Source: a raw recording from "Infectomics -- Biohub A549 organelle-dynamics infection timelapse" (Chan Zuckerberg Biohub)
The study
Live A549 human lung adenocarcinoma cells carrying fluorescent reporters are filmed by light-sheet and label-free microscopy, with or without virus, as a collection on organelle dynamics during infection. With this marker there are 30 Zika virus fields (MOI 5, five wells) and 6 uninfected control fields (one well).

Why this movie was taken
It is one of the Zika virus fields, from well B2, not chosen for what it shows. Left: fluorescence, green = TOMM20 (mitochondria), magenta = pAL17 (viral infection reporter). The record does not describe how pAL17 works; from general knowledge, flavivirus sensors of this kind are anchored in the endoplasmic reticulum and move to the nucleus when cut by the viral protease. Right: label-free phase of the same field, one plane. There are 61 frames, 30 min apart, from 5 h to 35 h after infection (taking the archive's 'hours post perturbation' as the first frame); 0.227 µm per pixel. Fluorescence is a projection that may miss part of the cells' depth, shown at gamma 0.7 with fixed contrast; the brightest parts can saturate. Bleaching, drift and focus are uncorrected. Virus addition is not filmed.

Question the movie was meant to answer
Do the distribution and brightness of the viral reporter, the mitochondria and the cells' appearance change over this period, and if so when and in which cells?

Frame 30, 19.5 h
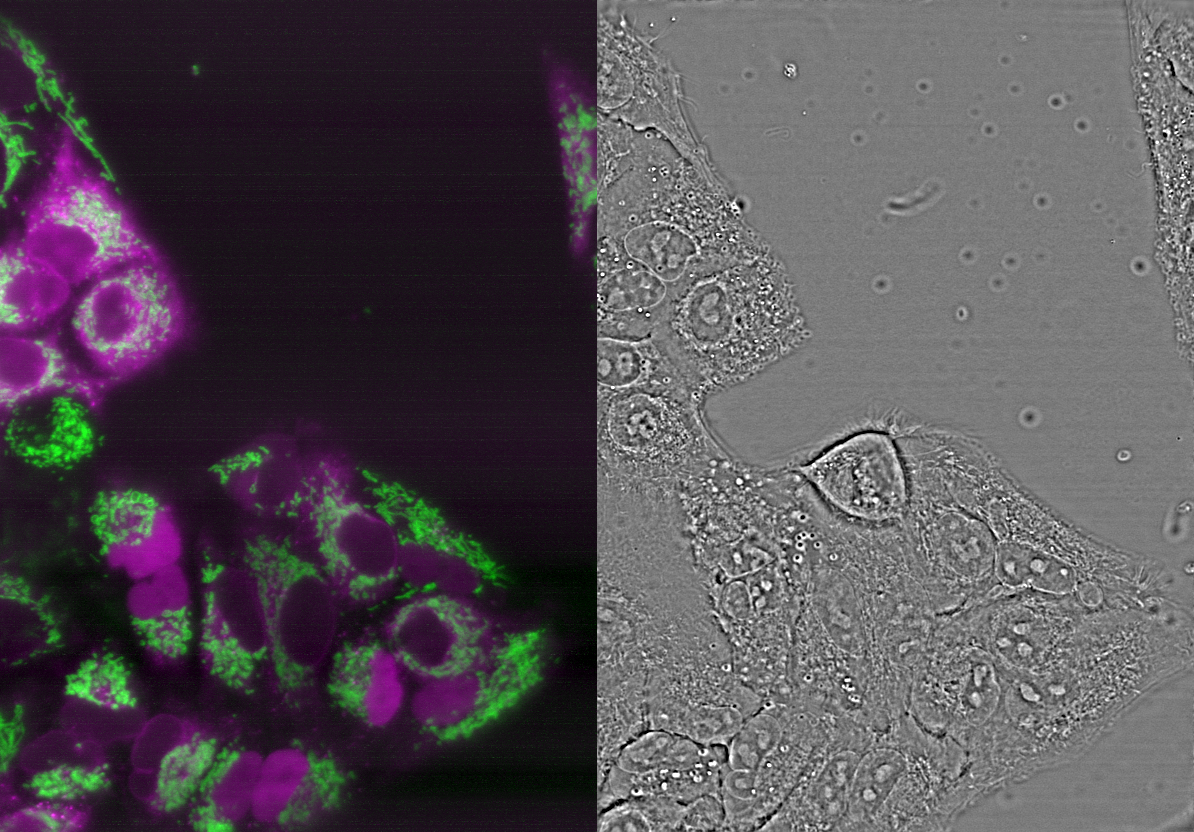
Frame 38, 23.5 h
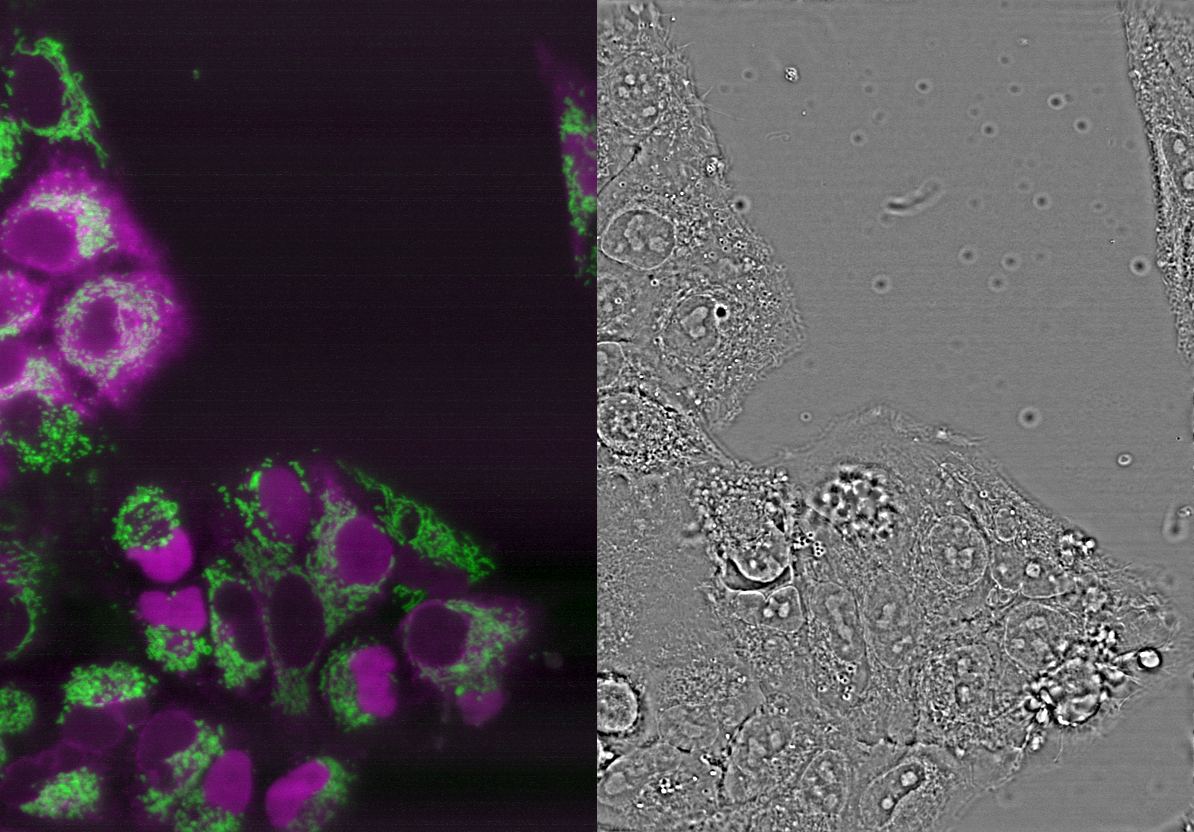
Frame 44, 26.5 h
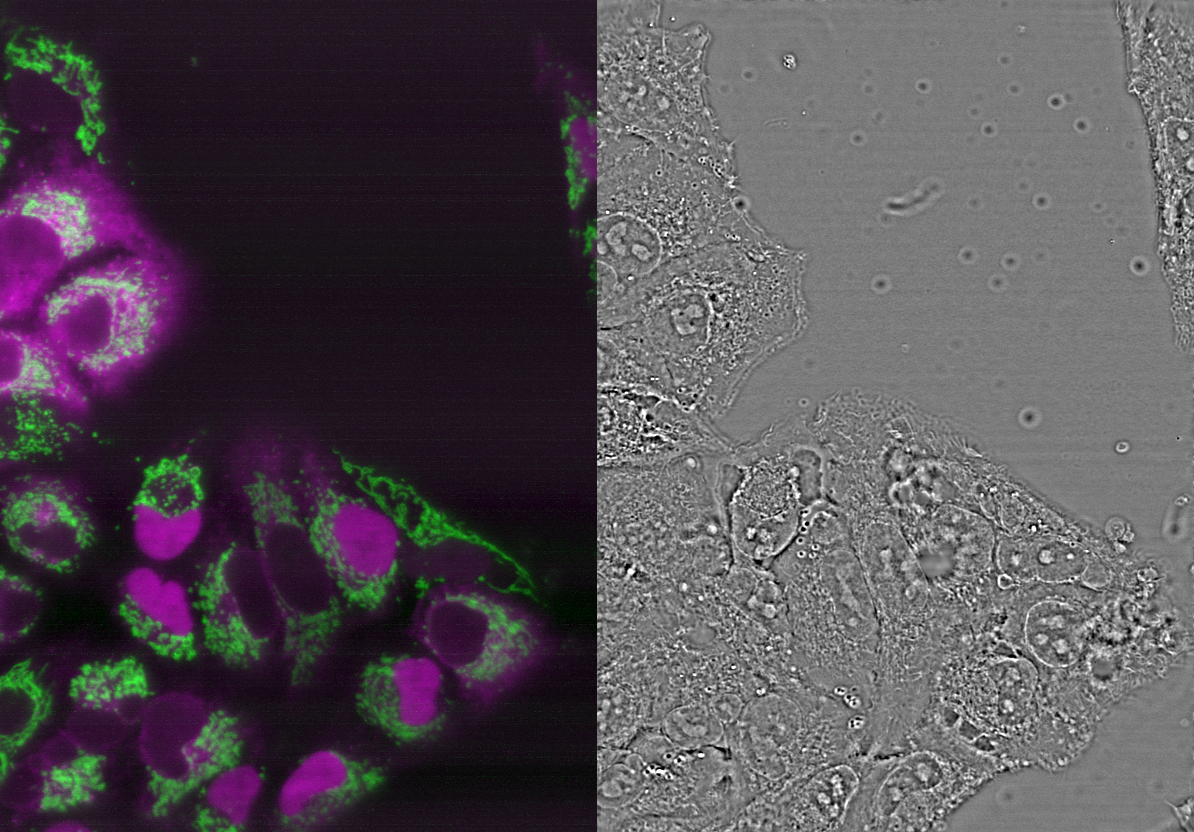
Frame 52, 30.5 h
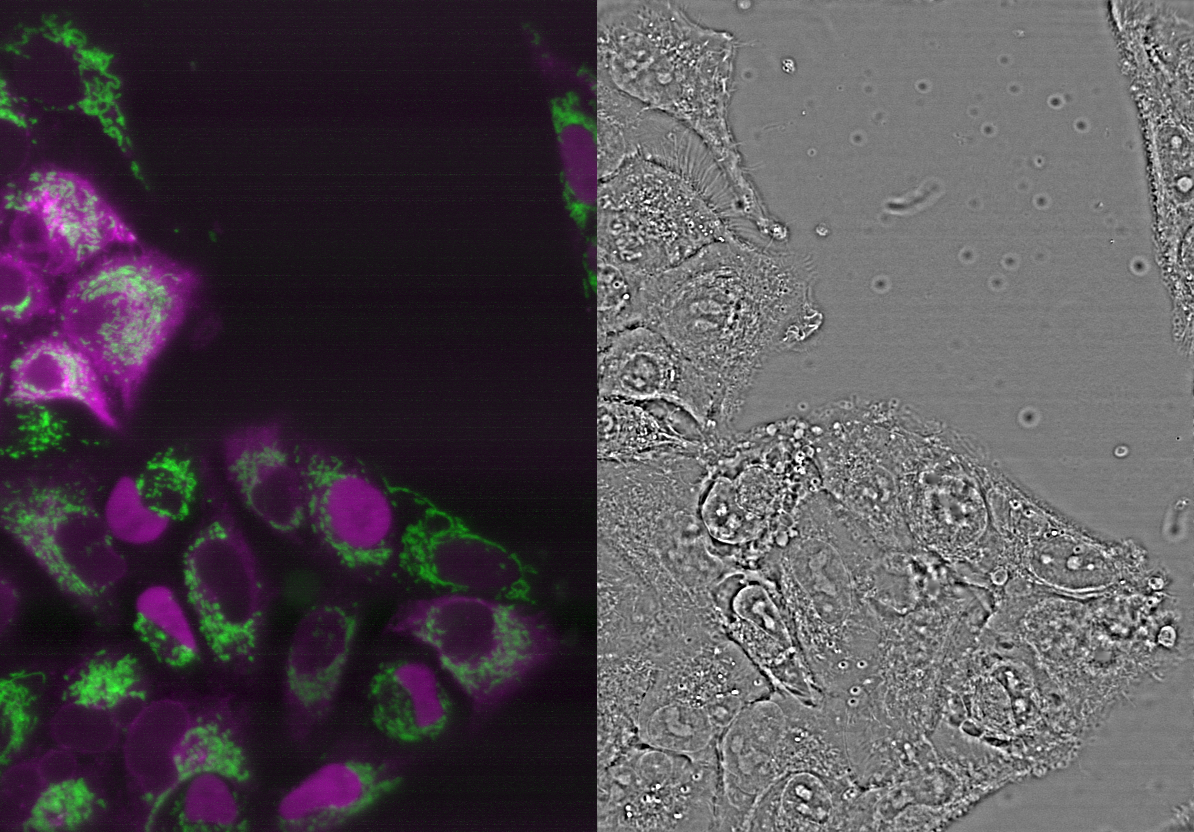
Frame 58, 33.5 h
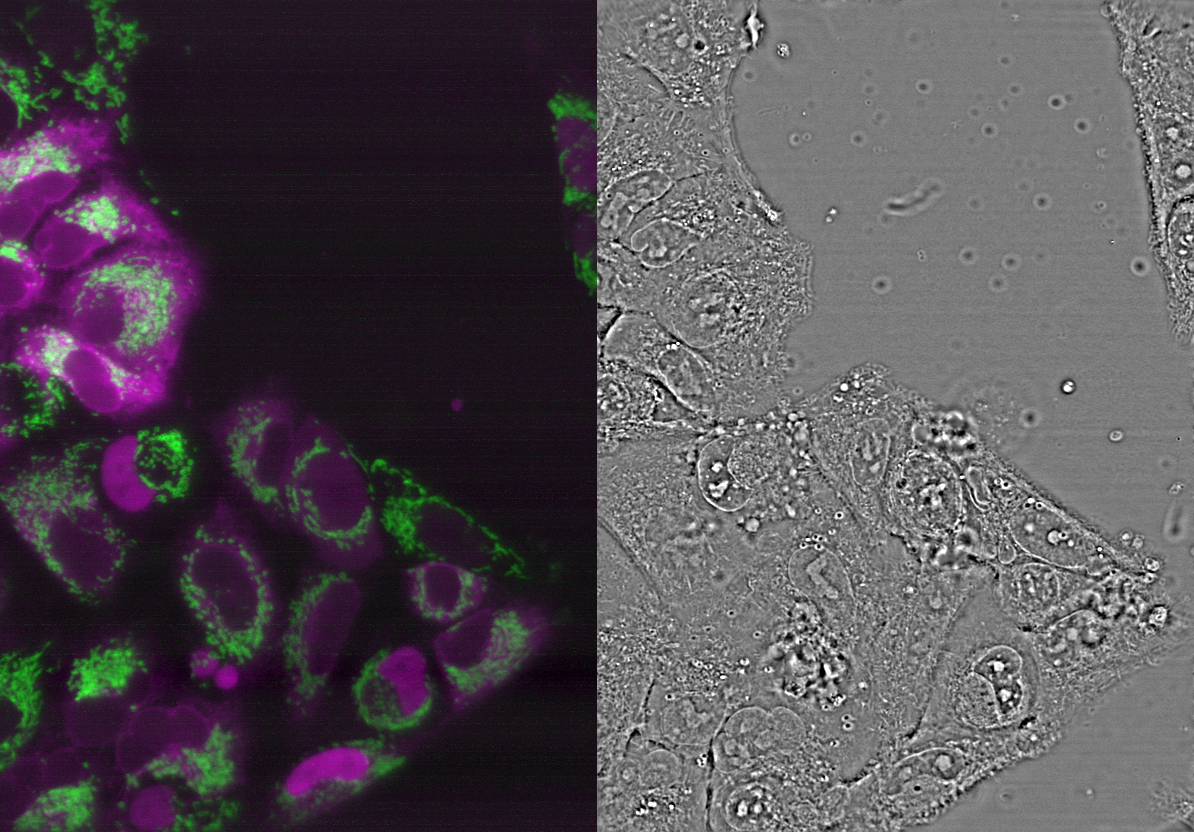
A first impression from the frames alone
Sister cells build mirror-image, mitochondria-caged round compartments that dent the reporter-filled nuclei. Seen: from 17-19 h each sister has its filled nucleus toward the other sister and a round zone edged by short, later ring-like mitochondria on the far side. The upper nucleus becomes a cap, then a crescent, around this zone and holds it to 35 h. Known: Zika replication membranes gather at the microtubule-organising centre on one side of the nucleus. Inference: each sister may build its compartment around its inherited centrosome, so the division axis would set the layout. A shell of mitochondria with few inside suggests dense content excludes them. The notes describe the compartment but not the mirror layout or its possible inheritance.

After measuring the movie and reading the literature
Infected sister cells with mirror-image, dented nuclei
In one Zika-infected field, two newly divided sister cells each formed a mitochondria-edged zone facing away from the other, and one zone clearly dented its nucleus; the zone looks like the known Zika replication compartment, and a mirror layout was also seen in one of three uninfected sister pairs.

Three tests the claim needs could not be run or went against it. No viral RNA, ER or centrosome marker exists, so the zone's identity and its inheritance are untested. No blinded count of divisions was made. The first reader's own refuter, mirrored pairs in controls, was met in kind: 1 of 3 hand-chosen uninfected pairs is clearly mirrored.

What is seen is nevertheless real in part. A cell rounds up at 16 h and yields two daughters whose filled nuclei face each other, with mitochondria on the far sides. At 17 h the mitochondria lie 17 and 15 degrees from the outward axis; at 25 h, 2 and 27 degrees; some frames in between and after are less tidy for the lower cell, up to 55. In the upper cell the patch opens into a shell around a granular round zone, and the nucleus becomes a crescent. The lower sister's zone is less regular, its dent is not supported by solidity, and it disintegrates at about 33.5 h. The upper cell loses the alignment, reaching 51 degrees by 30 h and about 90 by 33 h, while keeping its zone. Mirror symmetry is therefore temporary.

In the other movies the two halves separate. A zone beside a dented, reporter-filled nucleus recurs in 3 of 3 other infected movies, weakly in B4, and in at least two cells with no division in the frames viewed. I did not see it in 2 control movies, but controls lack filled nuclei, some control nuclei are bean-shaped, and my hollowness ratio overlaps between groups.

For the layout, 2 of 4 infected pairs are clearly mirrored: main, and B3 at frame 41 (10/43) though not at frame 32 (82/23). B4 is not; A3 points weakly outward. Among controls one pair is mirrored at frames 31 and 40, but not at frame 19 (151/36); two others are not clearly so. These numbers show only that infection is not required. They cannot show how common mirroring is in either condition.

The projection could flatten a shell into a ring, so a 3D cage is not established; phase and persistence argue that the zone itself is not a projection product.

The nearest paper opened, PMC8699624, describes a Zika compartment beside a bean-shaped nucleus by 24 h, closely associated with the centrosome. PMC13288479 reports clustering at the organising centre in A549. PMC10754076 found compartment movement independent of microtubules. What remains new is one pair's transient mirrored layout. I judge it most likely a known infection structure on a post-mitotic arrangement that can occur without virus.

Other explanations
A. Division axis sets the compartment's place (about 12%). For: main pair, and B3 at frame 41 (10/43). Against: B3 was 82/23 at frame 32; B4 is 119/11 and 133/3; A3 angles (36/37, 44/59) point outward but offsets are small (2.3-3.8 um) and mitochondria nearly ring the nuclei; 1 of 3 control pairs is equally mirrored; at least 2 cells (B3, A3) form a similar zone with no division in the frames viewed, though earlier divisions are not excluded; the upper main cell loses alignment while keeping the zone.
B. Plain vacuole (about 4%). For: mitochondria and reporter both low. Against: granular in phase, mitochondria inside.
C. Projection or focus artefact (about 2%). The projection may omit depth and can turn a 3D shell into a ring or put mitochondria above the nucleus, so 'caged' in 3D is not shown. It is unlikely to make the whole pattern: it persists over 30+ frames and one-plane phase shows a matching round area.
D. Non-specific organelle collapse in stressed cells (about 2% as the sole cause). For: lower sister dies at about frame 58. Against: the upper cell keeps its zone to 35 h. One notched control cap scored 2.5; filled control caps 0.87-0.98.

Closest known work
Nearest: PMC8699624 (opened, passages). Zika viroplasm in SNB19 cells is one toroidal or spherical compartment beside the nucleus in 79% of infected cells at 24 h; the nucleus is typically 'bean-like'; the centrosome is closely associated; the few mitotic cells appeared normal. Same: juxtanuclear zone, dented nucleus, timing. Differs: no sister-pair layout or mitochondrial rim in the passages read. Left as new: only the transient mirrored layout in a live infected pair.
PMC13288479 (opened, passages): in A549, Zika and West Nile replication vesicles cluster on one side of the nucleus at the MTOC; in West Nile infection mitochondria condense and colocalise with them by 30 h. Differs: mitochondria colocalised rather than at a rim; fixed cells; no sisters.
PMC10754076 (opened, passages): live imaging of Zika compartments merging beside the nucleus; movement independent of microtubules, which counts against a centrosome-driven position.
PMC5915449 (opened, passages): mitochondria aggregate close to Zika factories in Vero cells by EM.
PMC7381349 (opened, passages): Zika fragments mitochondria.
PMC12336820, PMC9640912 (not opened; abstracts): protease-reporter precedents.

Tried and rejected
A first hollow-zone script gave no output and was rerun on local crops. The rim/inner ratio was rejected as a classifier: controls ranged 0.87-2.54 plus a misplaced 4.42 (circle on nuclei), while infected zones included 0.98-1.04 (B3 pair at frames 32 and 35, B4 pair at 54), 1.30 (B4) and 1.33-1.39 (B3). The frame 61 'lower' entry in a check (413 um2) is another cell and was discarded; early upper-nucleus masks include the zone. Not done: a blinded count of all divisions. Searches for mirror sister organisation found nothing direct.

